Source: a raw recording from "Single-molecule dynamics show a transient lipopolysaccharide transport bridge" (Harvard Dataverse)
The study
The authors film bacteria (inferred to be live Escherichia coli) by TIRF microscopy, which lights only the side of each cell next to the coverslip, with one dye-labelled subunit (LptA, B, C, D or E) of the machine that carries LPS from the inner to the outer membrane.

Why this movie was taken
It is one of several recordings of cells carrying arabinose-inducible extra wild-type LptC, induced here (concentration unknown), with uninduced controls filmed alike. Yellow to white: labelled LptC, the inner-membrane-anchored subunit (dye unknown). Blue: cell bodies from one inverted phase-contrast still taken about 22 s earlier and repeated in every frame, so it cannot show change and may be offset. 150 frames, 0.10 s apart, 0 to 15.2 s, the start of a 51 s recording; no stimulus during it. Spot-rich 30.7 µm crop, 0.080 µm per pixel, smoothed, background-subtracted, fixed contrast, no bleach or drift correction. Brightness and spot counts are not comparable between movies. Spots can vanish by bleaching, blinking or leaving the lit zone; some may be dye on the glass.

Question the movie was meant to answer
How do labelled LptC molecules behave over time when extra LptC is induced, compared with uninduced cells?

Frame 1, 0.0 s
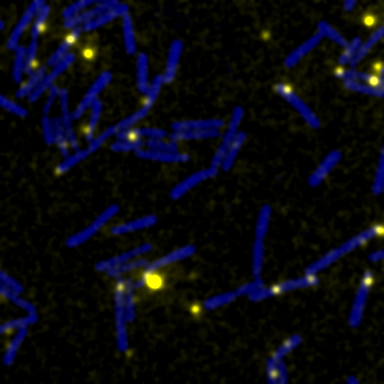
These rod-shaped cells, presumably E. coli, must keep supplying their outer membrane with LPS, which is made at the inner membrane and has to cross the watery periplasm. In the established model, the ATPase LptB drives LptF and LptG to pull LPS out of the inner membrane. LptC, held there by a single helix, passes it to a bridge of LptA that reaches LptD and LptE in the outer membrane. An LptC molecule built into a complete bridge is tied to both membranes and should barely move, whereas an unattached one should diffuse in the inner membrane, roughly a few tenths of a micrometre per 0.1 s frame. Induced extra LptC, presumably undyed, could compete for LptFG sites and leave more labelled LptC free, so the test is who stays put and who wanders.

At the start, labelled LptC is sparse: many cells show no distinct spot, others one or a few, several at or near cell poles or where cells meet. Faint diffuse signal along some cells may be moving LptC blurred during exposure, or just cell background. Isolated spots clear of any cell are probably dye on the glass, and the brightest, beside a cell, probably holds many dyes. One frame cannot separate bridged from free LptC.

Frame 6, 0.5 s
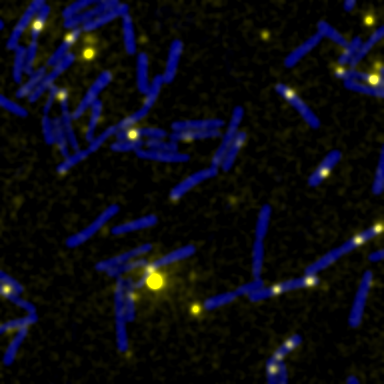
Within half a second, labelled LptC already seems to split into molecules that stay put and molecules that do not. Several hold their place, including one in the central cell cluster and one partway along a cell in the lower chain, as expected if they sit in a bridge tied to both membranes, though this is too short to prove it. In a lone rod, LptC near the pole barely moves at first, then shifts about 0.4 µm inward, mostly after 0.3 s, while steady dye on the glass shows no matching drift. That suggests slow or intermittent mobility, perhaps a loosely held molecule.

Elsewhere LptC comes and goes. It fades from one rod's pole by 0.5 s, while in a short isolated rod a faint spot sharpens in place, perhaps a wandering molecule slowing or dye brightening. An off-cell spot dims at 0.1 to 0.2 s and recovers, so blinking alone can mimic release and capture. Without uninduced cells, nothing here can be credited to extra LptC.

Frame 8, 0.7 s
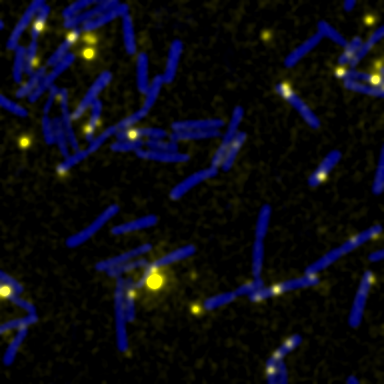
Labelled LptC keeps showing a mix of mobilities. In the central cluster and partway along a lower-chain cell, LptC still has not moved, consistent with anchoring in a bridge. In the short isolated rod it creeps about 0.35 µm over two frames, slower than expected for an unattached single-helix protein, so it may be loosely held or part of a larger assembly.

At the far end of the chain, two LptC spots in one rod dim together by 0.7 s. Weak signal remains about 0.7 µm from the polar one and 0.3 µm from the inner one. Molecules released to diffuse would blur like this, but bleaching with other LptC appearing nearby would look the same.

In the lone rod a second spot appears near the pole at 0.6 s, after the first had already slid inward alone, and by 0.7 s the two overlap. At least two labelled LptC molecules therefore share that cell end. An off-cell spot that brightens sharply is probably dye landing or blinking on the glass, not LPS-machine assembly.

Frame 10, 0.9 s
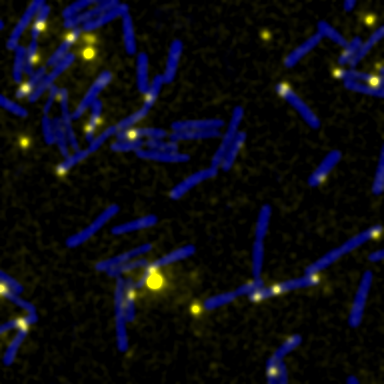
Labelled LptC keeps showing both behaviours, and the mobile fraction is now easier to see. In the bent cell group at the edge of the field, two LptC spots about 1.3 µm apart appear at 0.8 s, and by 0.9 s two overlapping spots sit where the cells meet. A jump of about 1 µm in 0.1 s would suit an unattached single-helix protein, but one dye going dark as another lights up would look the same.

In the far rod of the lower chain, LptC sharpens at the outer pole by 0.9 s. That makes permanent bleaching of everything there less likely, though blinking remains possible. The hooked cell loses its middle spot while its lowest one barely moves. LptC in the short isolated rod creeps less than 0.2 µm, then dims nearly in place, so release cannot be told from bleaching.

LptC in the central cluster and mid-chain still holds its position, consistent with bridge anchoring.

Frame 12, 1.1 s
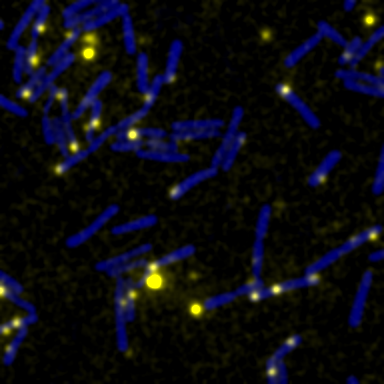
Labelled LptC keeps redistributing in some cells while holding still in others. In the bent cell group, the overlapping pair where the cells meet gives way to a single dimmer spot at 1.0 s, then to three separate weaker ones by 1.1 s, spread over roughly 2 µm. Unattached LptC diffusing in the inner membrane would do this, though at least one dye must have lit up or entered the lit zone.

LptC also appears at the end of a thin cell in the crowded group at 1.0 s and stays for two frames, perhaps a slowing molecule. In the upper-right group, one LptC spot vanishes in one step and a brighter one over two. A spot on bare glass vanishes abruptly too, so loss alone cannot show release from a bridge.

The short isolated rod keeps faint LptC at the same place, so complete bleaching there now looks unlikely. The central-cluster and mid-chain LptC still has not moved, which continues to fit anchoring.

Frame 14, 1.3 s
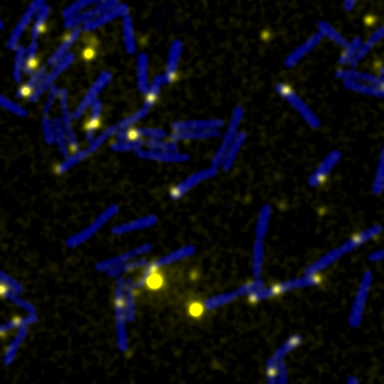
Labelled LptC is probably moving through the inner membrane of some cells, while other molecules stay held. In the far rod of the lower chain, signal shifts from the outer pole to a site about 1.4 µm inward: the pole dims at 1.2 s as the inner spot sharpens, and only the inner one is left at 1.3 s. Because the inner spot was already faintly present at 1.1 s, this need not be one molecule travelling; two dyes blinking, or one molecule slowing as another leaves, fits too. In the neighbouring chain cell, blurred LptC at the joint tightens within one frame, as if its motion slowed.

In the bent group, the three spots reduce mainly to one that stays put. At the near end of the hooked cell, LptC shifts only about 0.25 µm. The short isolated rod's LptC brightens where it had dimmed, strengthening the case for blinking or refocusing over release.

LptC in the central cluster and mid-chain remains fixed, still consistent with bridges.

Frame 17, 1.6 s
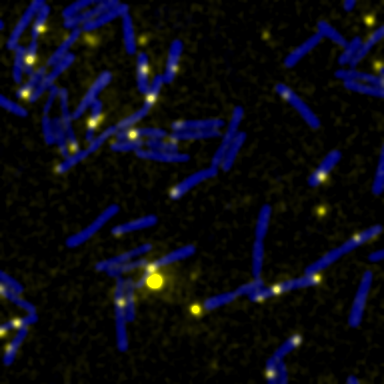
Labelled LptC now shows clearer signs of both arriving and slipping away. In a short upright rod near the crowded group, LptC appears mid-cell at 1.4 s and brightens almost in place through 1.6 s. A wandering molecule caught by a partly built machine would do this, but so would dye lighting up. In the neighbouring rod, LptC moves about 0.6 µm inward from the pole, mostly between 1.4 and 1.5 s, then pauses and dims, suggesting intermittent mobility. A broad smear near one end of another rod largely fades within a frame, as expected of unattached LptC.

LptC behaves differently at the lower chain's two joints. Beside the upright rod it fades by 1.5 s and a weaker spot appears about 0.6 µm away at 1.6 s. Beside the far rod, the LptC that tightened at 1.2 s stays within 0.1 µm through 1.6 s, so its slowing has lasted, as capture by a machine would predict. A bright off-cell spot also disappears, probably by bleaching.

LptC in the central cluster and mid-chain holds its place, still fitting bridge anchoring.

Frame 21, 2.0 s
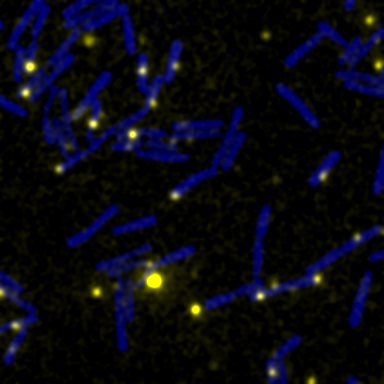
The mid-chain LptC no longer holds its place. Through 1.8 s it was as still as dye on the glass, about 0.02 µm per frame; at 1.9 s it starts to shift, and by 2.0 s it is about half as bright and 0.3 µm away, while LptC nearer the upright rod's joint brightens. Release from a bridge into slower membrane motion would do this, but bleaching beside another LptC molecule could look similar, so the stillness shows holding of limited duration. At the joint beside the far rod, LptC stays put.

In the crowded group, one LptC spot holds, shifts about 0.5 µm between 1.7 and 1.9 s, then holds again, suggesting intermittent tethering. LptC in the short upright rod has stayed mid-cell since 1.4 s, which modestly supports capture.

The hooked cell's upper-end LptC is gone by 1.8 s, and another in a vertical rod fades over several frames almost in place, perhaps through several dyes bleaching or slow exit from the lit zone. Off-cell dye also vanishes and appears, so losses alone remain ambiguous. Central-cluster LptC stays fixed.

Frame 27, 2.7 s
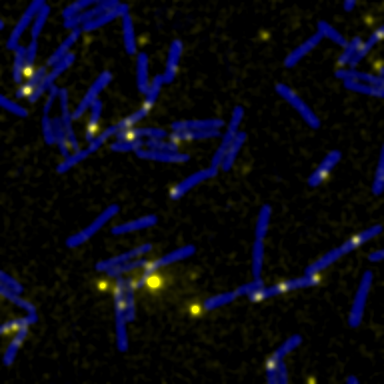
Labelled LptC continues to alternate between holding and moving. In the crowded group, one molecule shifts about 0.4 µm within a frame, then stays put from 2.1 s, while LptC in the hooked cell slips about 0.7 µm along it, mostly after 2.3 s. Both suggest temporary tethering. In the rods near the brightest spot, LptC fades from the upper end as another spot appears over 1 µm away and holds from 2.2 s, possibly diffusion then capture, possibly two dyes. In the bent group, a second LptC settles beside the first.

LptC in the short upright rod fades between 2.2 and 2.4 s, so its stay lasted under a second, ended by release or bleaching. Far-rod LptC dims at 2.3 s and returns in place, favouring blinking. Mid-chain LptC brightens again about 0.5 µm from its old site and wanders roughly 0.2 µm per frame, so a molecule remains but no longer looks anchored. An off-cell spot jumps about 0.7 µm and brightens, so jumps alone do not prove membrane diffusion.

Central-cluster LptC is still until 2.3 s, then begins shifting about 0.1 to 0.2 µm per frame, so its hold is loosening too. LptC at the chain joint beside the far rod remains as steady as dye on glass.

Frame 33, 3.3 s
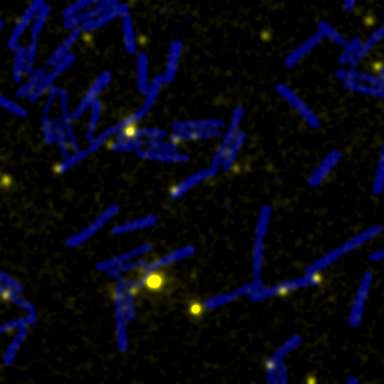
LptC that looked firmly held now clearly moves. The central-cluster spot dims sharply at 2.9 s, recovers in place at 3.0 s, then ends about 0.3 µm away after frame-to-frame shifts of up to about 0.3 µm; mid-chain LptC wanders similarly. Dye on the glass stays within 0.1 µm, so stage drift cannot explain either. Both behave like molecules freed from a firm hold but still slowed, perhaps LptC in a complex without a bridge, although several blinking dyes could contribute. LptC at the chain's next joint and in the lower bent cell does hold still, still fitting a bridge.

Labelled LptC is lost from many cells. The short isolated rod loses it in one frame. In the far rod it fades by 3.0 s. In the upper-left cells two neighbours, and one further rod's long-held spot, vanish between 3.2 and 3.3 s, most simply by bleaching or blinking, because diffusing molecules would often reappear nearby. Dye on the glass disappears too.

New LptC appears at a slender cell's pole at 3.0 s and stays, possibly captured, possibly a dye switching on.

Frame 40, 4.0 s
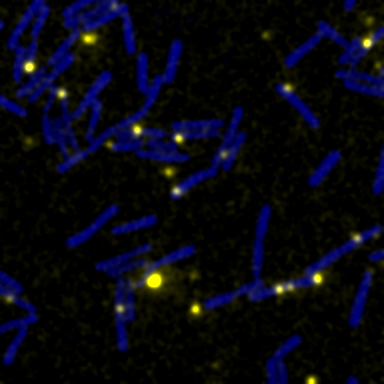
LptC keeps trading between held and mobile, but only one of the last note's bridge candidates lasts. At the chain's next joint LptC holds through 4.0 s, while in the lower bent cell it vanishes between 3.5 and 3.7 s, leaving release or bleaching open. The slender cell's polar LptC dims, rebrightens at 3.7 s and is gone by 3.9 s, so any capture lasted under a second.

Central-cluster LptC moves about 0.6 µm by 3.5 s, then stays within 0.3 µm while dimming and recovering, probably a loosely held molecule. Mid-chain LptC nearly disappears at 3.4 to 3.5 s, and two spots about 1 µm apart replace it from 3.6 s, so at least two dyes were involved.

In the far rod, signal shifts again from outer pole to a site about 1.4 µm inward, between 3.9 and 4.0 s. Diffusion between two holding sites or alternating blinking both fit. In the lone rod, faint LptC slides about 0.9 µm to the pole between 3.6 and 4.0 s and sharpens, as a slowing molecule would. One upper-left site lost at 3.3 s lights again within about 0.2 µm at 3.9 s, and curved-rod polar LptC goes dark at 3.4 s and returns close by, so some of those losses were probably blinks.

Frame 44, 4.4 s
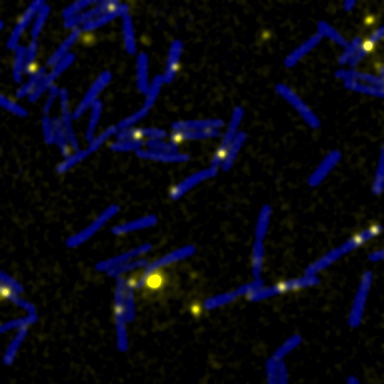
Labelled LptC now leaves its steadiest site. At the chain's next joint, where it had kept within 0.1 µm since 1.2 s, it stretches at 4.1 s, sharpens at 4.2 s, smears at 4.3 s and is gone by 4.4 s. A hold of nearly 3 s, as still as dye on the glass and entered by a mobile spot in the same cell, is the best match here to an LptC molecule joining a bridge. Smearing before loss hints at release into the inner membrane more than one-step bleaching does, though several dyes could mimic it. Mid-chain LptC beside it stays close to its place.

In the far rod, LptC lights the outer pole from 4.2 s while the site 1.5 µm inward stays lit, so at least two dyes are present, and the earlier shifts need not be one molecule travelling.

Central-cluster LptC creeps another 0.4 µm, mostly after 4.2 s, while a second molecule in the cluster barely moves. The lone rod's polar LptC fades gradually.

New holding sites appear: LptC brightens in place where two rods cross and persists from 4.1 s, and it sharpens in an upright rod at 4.4 s. Capture and blinking both fit, since off-cell dye also switches on and off.

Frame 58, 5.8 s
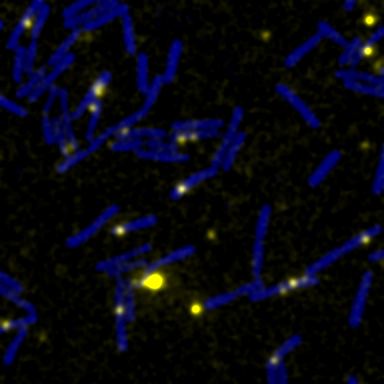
Labelled LptC shows real travel, brief stays and slow drift. In the far rod, between 4.3 and 4.7 s, polar LptC slides about 0.7 µm inward while the inner spot moves about 0.5 µm outward until the two merge, frame-by-frame motion that blinking would not produce. The merged signal fades by 5.3 s and reappears close by from 5.6 s.

In the curved rod below the central cluster, polar LptC stays near its site until 4.9 s, then creeps about 0.6 µm inward. LptC beside the brightest spot keeps its place to about 0.2 µm, but steps about 0.13 µm per frame, more than twice the jitter of dye on glass, so it looks loosely held rather than locked between both membranes.

Other holds end. LptC in the upright rod stays until 5.3 s, then fades. It appears near a lone rod's pole at 4.8 s and is gone by 5.3 s, too brief to suggest a stable bridge. A short rod below the curved one gains LptC at 4.8 s and keeps it near one place.

Central-cluster LptC nearly vanishes at 4.9 s but returns nearby, favouring blinking; after 5.4 s it slides about 0.7 µm and fades by 5.8 s. Near the crowded group, elongated signal strengthens, probably mobile or several LptC molecules.

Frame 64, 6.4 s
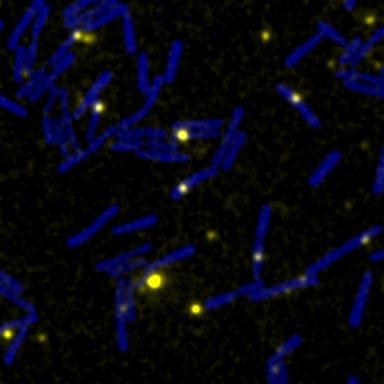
Labelled LptC keeps trading places between held and mobile. The central cluster's original molecule, already sliding, is gone by 5.9 s; the bright LptC still in that cluster is a second one, about 4 µm along, which stays within 0.2 µm. In the lone diagonal rod near the upper-right group, faint LptC at 5.9 s drifts about 0.5 µm inward and sharpens by 6.2 s, then stays; in the upright rod of the lower chain a spot builds by 6.2 s and stays nearby. Slowing into capture fits both, as does dye switching on.

In the crowded group, elongated signal largely disappears within one frame as a spot over 1 µm away brightens and persists. Mobile LptC being caught is tempting, but the spot was already there, so two molecules are likelier. Mid-chain LptC splits, shifts and fades, suggesting loose tethering.

Other stays end: the short rod's LptC fades in place by 6.1 s, after just over a second. LptC in the vertical rod beside the brightest spot dims out at 6.0 s but is back within about 0.2 µm by 6.3 s, which favours blinking over release. Curved-rod and far-rod LptC stay near their sites. Off-cell dye also dims, so losses remain ambiguous.

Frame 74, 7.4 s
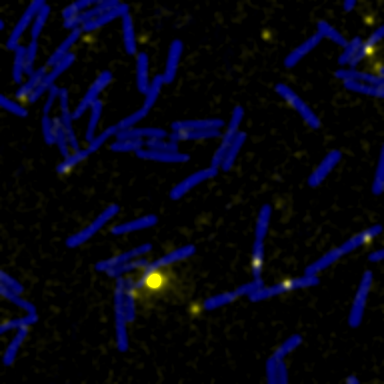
Labelled LptC is mostly leaving its holding sites, and where it persists it tends to move slightly or flicker. In the upright chain rod, LptC creeps about 0.5 µm along the cell by 6.9 s, then holds, which fits loose tethering better than an unbroken bridge. Curved-rod LptC resumes moving: it slips up to about 0.5 µm back toward the pole, partly returns, and is gone by 7.4 s.

The lone diagonal rod's LptC dims at 6.7 s and is lost by 6.9 s, so any capture lasted under a second. Two crowded-group spots vanish in that same window. The central cluster's second LptC spot drops sharply by 6.6 s but leaves a weaker signal in place until 7.2 s, suggesting several dyes bleaching or blinking rather than one release.

Mid-chain LptC reappears, briefly as two overlapping spots, so more than one molecule is present. Far-rod LptC dims and returns in place. In the upper-right group LptC lights again from 6.7 s, within about 0.3 µm of where it faded at 6.2 s, and brightens there, so blinking is likelier than a new capture.

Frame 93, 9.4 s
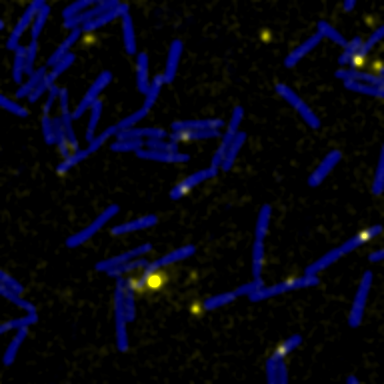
Labelled LptC shows long loose stays as well as clear travel. In the far rod it stays within about 0.3 µm of the same place throughout, as it has since about 5.6 s, one of the longest stays so far; but it steps about 0.1 µm per frame, over twice the jitter of dye on glass, which suits a slowly moving complex better than a locked bridge.

At the long chain's pole, bright LptC holds within about 0.3 µm from 7.5 to 8.7 s, then shifts about 0.5 µm to the very tip as it dims, and is nearly gone by 9.4 s. In the upper-right group, LptC travels about 1.2 µm, mostly before 8.4 s; it is dark at 8.8 s and back almost in the same place by 9.1 s, probably one slowing molecule that blinks. The lone diagonal rod's LptC, lit at 8.4 s, slides about 0.8 µm to the pole by 8.9 s and then fades.

The central cluster's second site and the curved rod regain LptC near their old places, by blinking or fresh molecules. Upright-chain LptC, held since 6.9 s, almost disappears by 9.4 s. Mid-chain LptC becomes two resolved spots about 1 µm apart at 8.8 to 8.9 s, then one, so two molecules are likelier than release and recapture. The bottom bent cell keeps LptC within about 0.5 µm from 7.8 s, so it is probably tethered.

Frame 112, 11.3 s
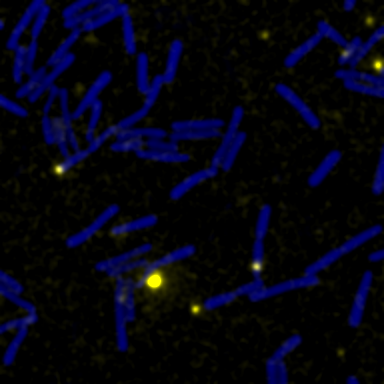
Most LptC molecules that looked tethered at 9.4 s are lost, while others appear and move. The upright chain rod reverses its apparent loss: LptC returns near its old site by 10.0 s, brightens, and creeps about 0.7 µm along the cell by 11.3 s. Blinking dye on a loosely held molecule fits this better than an unbroken bridge, though a fresh molecule could have arrived.

In a slim rod beside the long chain, LptC brightens at 10.0 s, slips about 0.7 µm along it by 10.4 s and 1.3 µm by 10.6 s, then weakens, a continuous slide that fits a mobile inner-membrane molecule. In the short rod above the brightest spot, faint LptC is spread along the cell, gathers at one pole at 10.7 s, then blurs again, suggesting a mobile molecule that briefly slows.

Far-rod LptC, in place for nearly 5 s, vanishes at 10.4 s in one frame from full brightness, which bleaching or blinking explains more simply than gradual release. Curved-rod LptC holds until 10.6 s and also vanishes in one frame; the bottom bent cell fades by 10.0 s. At the long chain's pole, faint LptC has lain near the tip since 10.5 s and brightens in place at 11.2 s, more like dye recovering than a newly captured molecule.

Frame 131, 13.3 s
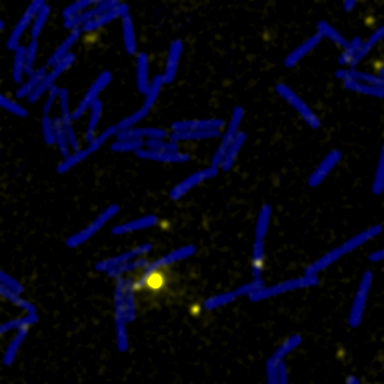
Labelled LptC is mostly making stays of one to two seconds, and the best-held molecule flickers without leaving. In the upright chain rod, LptC stops its earlier creep and stays within about 0.3 µm to 13.3 s, dimming at 12.2 and 13.0 s and recovering each time. Blinking of a tethered molecule fits better than repeated release. It still steps about 0.12 µm per frame, at least twice the jitter of dye on glass, so the tether looks loose rather than an LptC locked between both membranes.

LptC at the long chain's pole stays near the tip, dims, then from 12.2 s appears as two spots, bright and about 0.6 µm apart at 12.6 s; it fades by 13.0 s and is gone by 13.3 s. At least two dyes were there, so this was not one captured molecule. In the short rod, mobile LptC sharpens at the pole at 11.6 s and is largely gone by 11.9 s; the later spot beyond its opposite end is probably dye on glass. LptC at the lower chain's next joint is similarly brief.

Beside the brightest spot, LptC blurred at 13.0 s tightens by 13.3 s, perhaps slowing. Dye between upper-right cells vanishes and returns in place, as blinking would.

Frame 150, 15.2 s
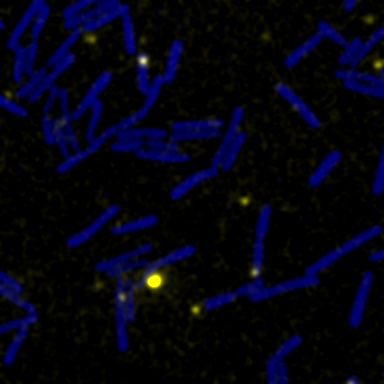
Labelled LptC in the upright chain rod now slides. It stays near its site until 14.6 s, dimming and shifting about 0.3 µm sideways around 13.9 s, then moves about 0.7 µm toward the joint over several frames, reaching it by 15.2 s. Because the spot stays visible along the way, loose tethering that lets go fits better than an unbroken bridge or a second dye lighting elsewhere.

Other stays are brief. LptC in the lone diagonal rod slides about 0.7 µm between 13.5 and 13.9 s, flickers near there to 14.4 s and is gone by 14.6 s. In the upper-right group LptC brightens sharply at 14.4 s, stays within about 0.3 µm and fades by about 15.0 s; in the crowded group it sharpens at 14.3 to 14.6 s before blurring. The possible slowing beside the brightest spot was transient. In a short upright rod, polar LptC lights at 14.5 s, dims, and returns in place, favouring blinking.

Off-cell dye also flashes on and off. So LptC here mostly shows temporary holding, but without uninduced cells extra LptC cannot be credited.

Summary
In the established model, LptC sits in the inner membrane by one helix, receives LPS that LptB2FG extracts and passes it to an LptA bridge leading to LptD and LptE. Bridged LptC should barely move, while unattached LptC should wander within about a frame.

Labelled LptC showed both behaviours here, but most stays were temporary. Three clear holds were as still as dye on the glass: mid-chain to 1.8 s, central cluster to 2.3 s and the chain joint from 1.2 to 4.2 s. Mid-chain and central LptC then moved about 0.2 µm per frame, and the joint's LptC smeared before it was lost. Dye on the glass did not drift. Most other stays, including far-rod LptC from 5.6 to 10.3 s and upright-rod LptC before its slide at 14.6 s, wobbled about 0.1 µm per frame, so they look loosely held.

Distinct on-cell spots fell from about 23 to about 4. Bleaching probably explains much of this: several persistent glass spots dimmed by about two-thirds, although new glass spots kept their number nearly level.

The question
Largely for the behaviour, not for the comparison by itself. With extra LptC induced, labelled LptC mixes firm holds of about two to three seconds, looser stays of under one to several seconds, and slides of 0.5 to 1.3 µm. That fits LptC that is often not locked into a lasting bridge, but bleaching, blinking and neighbouring dyes can imitate release and capture.

Uninduced recordings hint at a difference. Glass-still stretches made up about 12% and 23% of tracked 0.8 s windows in two uninduced fields, against 10% here and 2% and 0% in two other induced fields. Displacement by extra LptC would do this, but one spot still for 15 s, perhaps dye under a cell, gave over half of the 23%, and fields differ in brightness and crowding. Pooled trajectories are needed.

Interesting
1. LptC can switch from a firm hold to slow movement, as mid-chain at 1.9 s and in the central cluster at 2.4 s. It may leave a bridge yet stay in LptB2FGC, or another dye may take over. Confidence: moderate for the switch, low for cause. Track LptC with LptB or LptF in a second colour, and deplete LptA.

2. LptC spots often lie at poles and cell joints. The long chain's pole is lit at 0.0 to 2.2, 2.9 to 3.7, 7.4 to 9.4 and 10.5 to 13.0 s. Poles might trap machines, or curved and overlapping membrane may concentrate signal; dye on glass beside the tip is possible. Confidence: low. Map positions on simultaneously imaged outlines against a freely diffusing membrane protein.

3. Spots go dark and return nearly in place, as at an upper-left site between 3.3 and 3.9 s and in the upright rod at 12.2 to 13.3 s. Blinking is likelier than rebinding at a reusable site. Confidence: moderate. Compare fixed cells and different laser powers.

